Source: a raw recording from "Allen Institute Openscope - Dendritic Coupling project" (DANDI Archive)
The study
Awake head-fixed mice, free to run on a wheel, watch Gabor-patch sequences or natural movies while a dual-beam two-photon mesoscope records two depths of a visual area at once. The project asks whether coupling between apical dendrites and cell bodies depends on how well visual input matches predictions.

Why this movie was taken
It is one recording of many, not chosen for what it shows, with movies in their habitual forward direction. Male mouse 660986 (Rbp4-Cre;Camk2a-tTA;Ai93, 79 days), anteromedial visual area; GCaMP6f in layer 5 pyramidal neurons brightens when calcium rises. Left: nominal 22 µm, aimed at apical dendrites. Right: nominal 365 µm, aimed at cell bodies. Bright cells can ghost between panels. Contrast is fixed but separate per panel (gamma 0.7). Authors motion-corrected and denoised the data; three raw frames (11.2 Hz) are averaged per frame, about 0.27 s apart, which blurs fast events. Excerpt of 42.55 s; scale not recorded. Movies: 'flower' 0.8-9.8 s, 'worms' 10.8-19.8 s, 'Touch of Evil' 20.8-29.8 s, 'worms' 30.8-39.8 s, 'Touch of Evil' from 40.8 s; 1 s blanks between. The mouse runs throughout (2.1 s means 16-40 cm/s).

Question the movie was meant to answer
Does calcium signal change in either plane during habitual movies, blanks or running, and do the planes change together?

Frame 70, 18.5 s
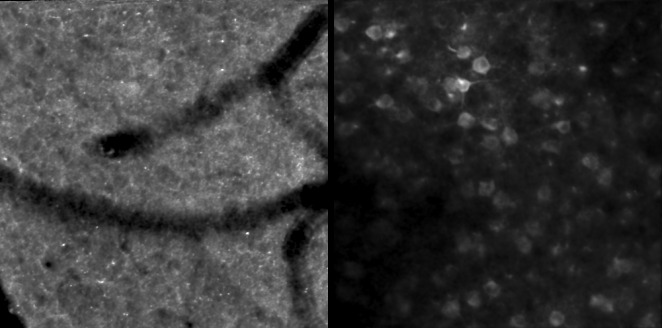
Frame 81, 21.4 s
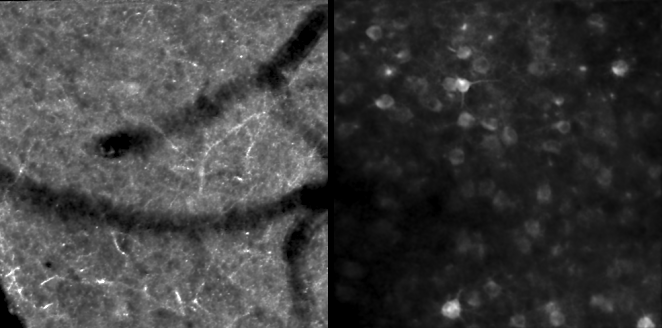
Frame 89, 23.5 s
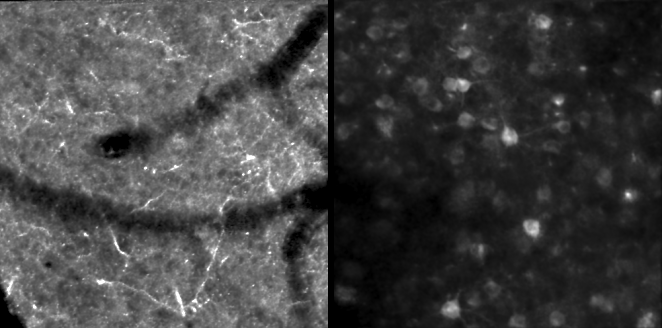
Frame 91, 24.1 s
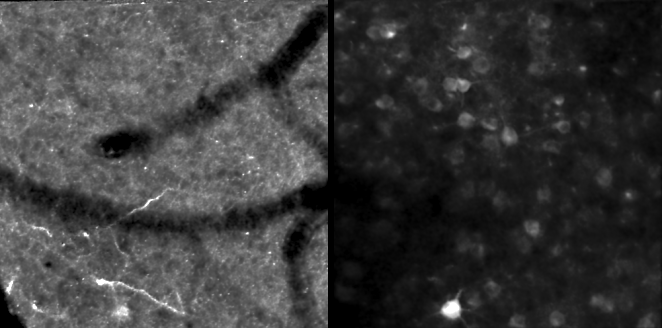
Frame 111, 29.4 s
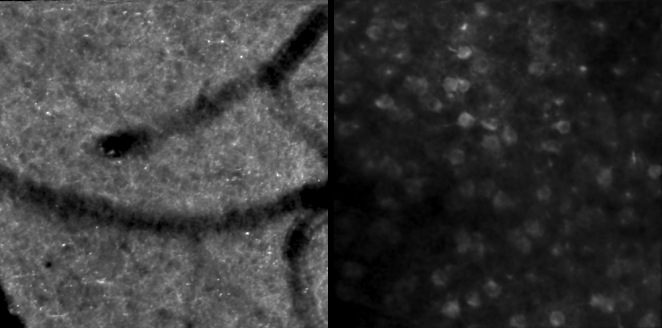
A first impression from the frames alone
Two touching neurons divide the movie: one marks starts, the other the end of 'worms' and the blank. One member rises within a second of all five movie starts and is alone intense at 31.6 s. The other is alone bright at 18.2-20.6 s and 38.8-41.5 s, from late 'worms' through the blank, in both showings. It stays quiet around the end of 'Touch of Evil' (29.2-30.2 s). Such close neighbours having nearly complementary timing is notable. The second cell could be driven by late 'worms' content, by movie offset, or by anticipation of the next familiar movie. It begins before offset in both showings, which argues against pure offset. It also fires at some starts, so the division is not strict.

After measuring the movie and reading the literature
Touching neurons differ, but are not complementary
Of two touching neurons in one mouse's visual cortex, one lit up at all five film starts in a 42-second excerpt and the other was bright through the blank after both 'worms' showings, but they also rose together at three starts, and two showings are too few to tell film content from chance or anticipation.

Two cell bodies that touch in the deep plane of one mouse's visual area AM behave differently during familiar films. The difference is real: correlation maps cut along their border, and each leaks only about 7-8% of its signal into the other. What drives the second cell cannot be settled here. There are two 'worms' showings, both followed by the same film, and a search over all cells gives p = 0.09-0.11.

The left cell, A, brightens at 5 of 5 film starts and is the only one of 123 cells to do so clearly; at looser thresholds 4 to 9 cells pass. Only time shifts of one or two frames keep a cell that good. Its delay is 0.24-0.44 s for 'flower' and 'worms' and 0.88-0.95 s for 'Touch of Evil'. Among 12 other cells responding to both kinds, 11 are also later for 'Touch of Evil', though an unpaired comparison is not significant (p = 0.28). I infer that A follows the first effective visual change. A also correlates negatively with running (r = -0.68), which is not separable from film starts; such correlations are known in AM (PMC8967903).

The right cell, B, is bright through 2 of 2 blanks after 'worms' and 0 of 2 others. Unsaturated neurites agree. The proposed division of labour fails: B rises with A at 3 of 5 starts, has a separate event in mid-'flower', and the traces correlate at +0.32 to +0.35, more than 93% of distant pairs.

A pure response to the film ending does not fit: in the second showing B rises a second early, and it is silent after 'Touch of Evil'. Rigid locking to one image does not fit either: the large rise comes about 9.0 s and 8.0 s into the clip, while another cell repeats within about one frame. This looseness is not special, since 18 of 56 repeating cells shift by 0.8 s or more. Loose tuning to late-'worms' content fits best, because the population repeats for 'worms', but chance remains a serious rival. Anticipation has no positive support: B jumps and does not ramp.

Three-frame averaging cannot create these patterns. Display clipping exaggerates B's plateau, and the short excerpt could by itself create the apparent rule.

AM cells with several preferred moments in a film are established (PMC10619982). What remains is one example of a touching pair. No other opened movie shows this pair watching films, and none of 236 cells in three other film recordings passes B's late-'worms' criterion. The deciding test is every 'worms' ending in the full session, split by the next clip.

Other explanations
1. B's match is chance, about 25%. For: field-wide p = 0.09-0.11; 4 late-worms-selective cells against 2.8 by shift, maximum 9; large rise shifts about 0.9 s. Against: per-cell p = 0.01-0.03, but B was chosen after seeing it.
2. Pure offset response, under 5%. For: the worms 1 large rise coincides with offset. Against: worms 2 rise is 1 s before offset; no comparable response at 2 of 2 other complete offsets (only a small hump after flower).
3. Anticipation of the next movie, about 4%. For: B is active before 2 of 2 'Touch of Evil' starts. Against: clip order is not fixed across excerpts (worms follows worms in rec_15985108); rises are abrupt; only a small hump before worms 1 and nothing before worms 2. Worms was always followed by 'Touch of Evil' here, so content and expectation are confounded.
4. Running. A against speed r = -0.68 (lower than all 19 shifts, p about 0.05), B r = -0.33. Slower bins also hold several starts, so a contribution to A is not excluded. B: 36-37 cm/s at the first worms end, 25 at the second, so speed alone does not explain it. Negative running correlations in AM are known (PMC8967903). Pupil and gaze are unavailable.
5. Leak or plane ghost: rejected as cause of the separate timing.

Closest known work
Nearest: PMC10619982 (opened, passages). 97% of thalamo-cortical units including AM-PM are movie-selective, with more than 5 movie-fields per visual cell. Same: cells in AM with several preferred moments in a film. Left as new: only the single example of a touching layer 5 pair, one of them bright through the blank after one clip; no new kind of response.
PMC8397750 (opened, passages): V1 L2/3 film responses are episodes precise in time but varying in gain. Same: A's repeated rise with varied amplitude. Differs: B's shift does not fit precise timing.
PMC10192216 (opened, passages): population transients at stimulus onset and offset. Differs: Gabors/flow, averages.
PMC13496207 (opened, passages): ramp-up and ramp-down cells in passive visual cortex, argued not to be prediction. Differs: L2/3, short stimuli; B does not ramp.
PMC8967903 (opened, passages): net negative running correlation in AM during stimuli. Bears on A's correlation with speed.
PMC10860604 (keyword search only): no match.

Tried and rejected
Leak, ghosting, drift and repeated frames as causes of the differing traces. Averaging of 3 raw frames limits timing to about 0.27 s, too coarse for sub-frame order but too fine to create the 0.9 s shift or the 0.6 s delay. Display clipping flattens B at 39.1-40.7 s, so unsaturated neurites were used. Excerpting is the real risk: two worms showings, both followed by 'Touch of Evil', can create an apparent rule. The authors' denoising could smooth traces; raw data were not available. Complementary timing: rejected. Pure offset: rejected. Tight image lock for B: not supported. My earlier idea that B is looser than its neighbours: dropped, 18 of 56 repeating cells shift as much. Re-finding the pair in the day-92 Gabor session: B varies only 1744-2067 units and A's position is dim; uninformative. First script failed on a missing module.

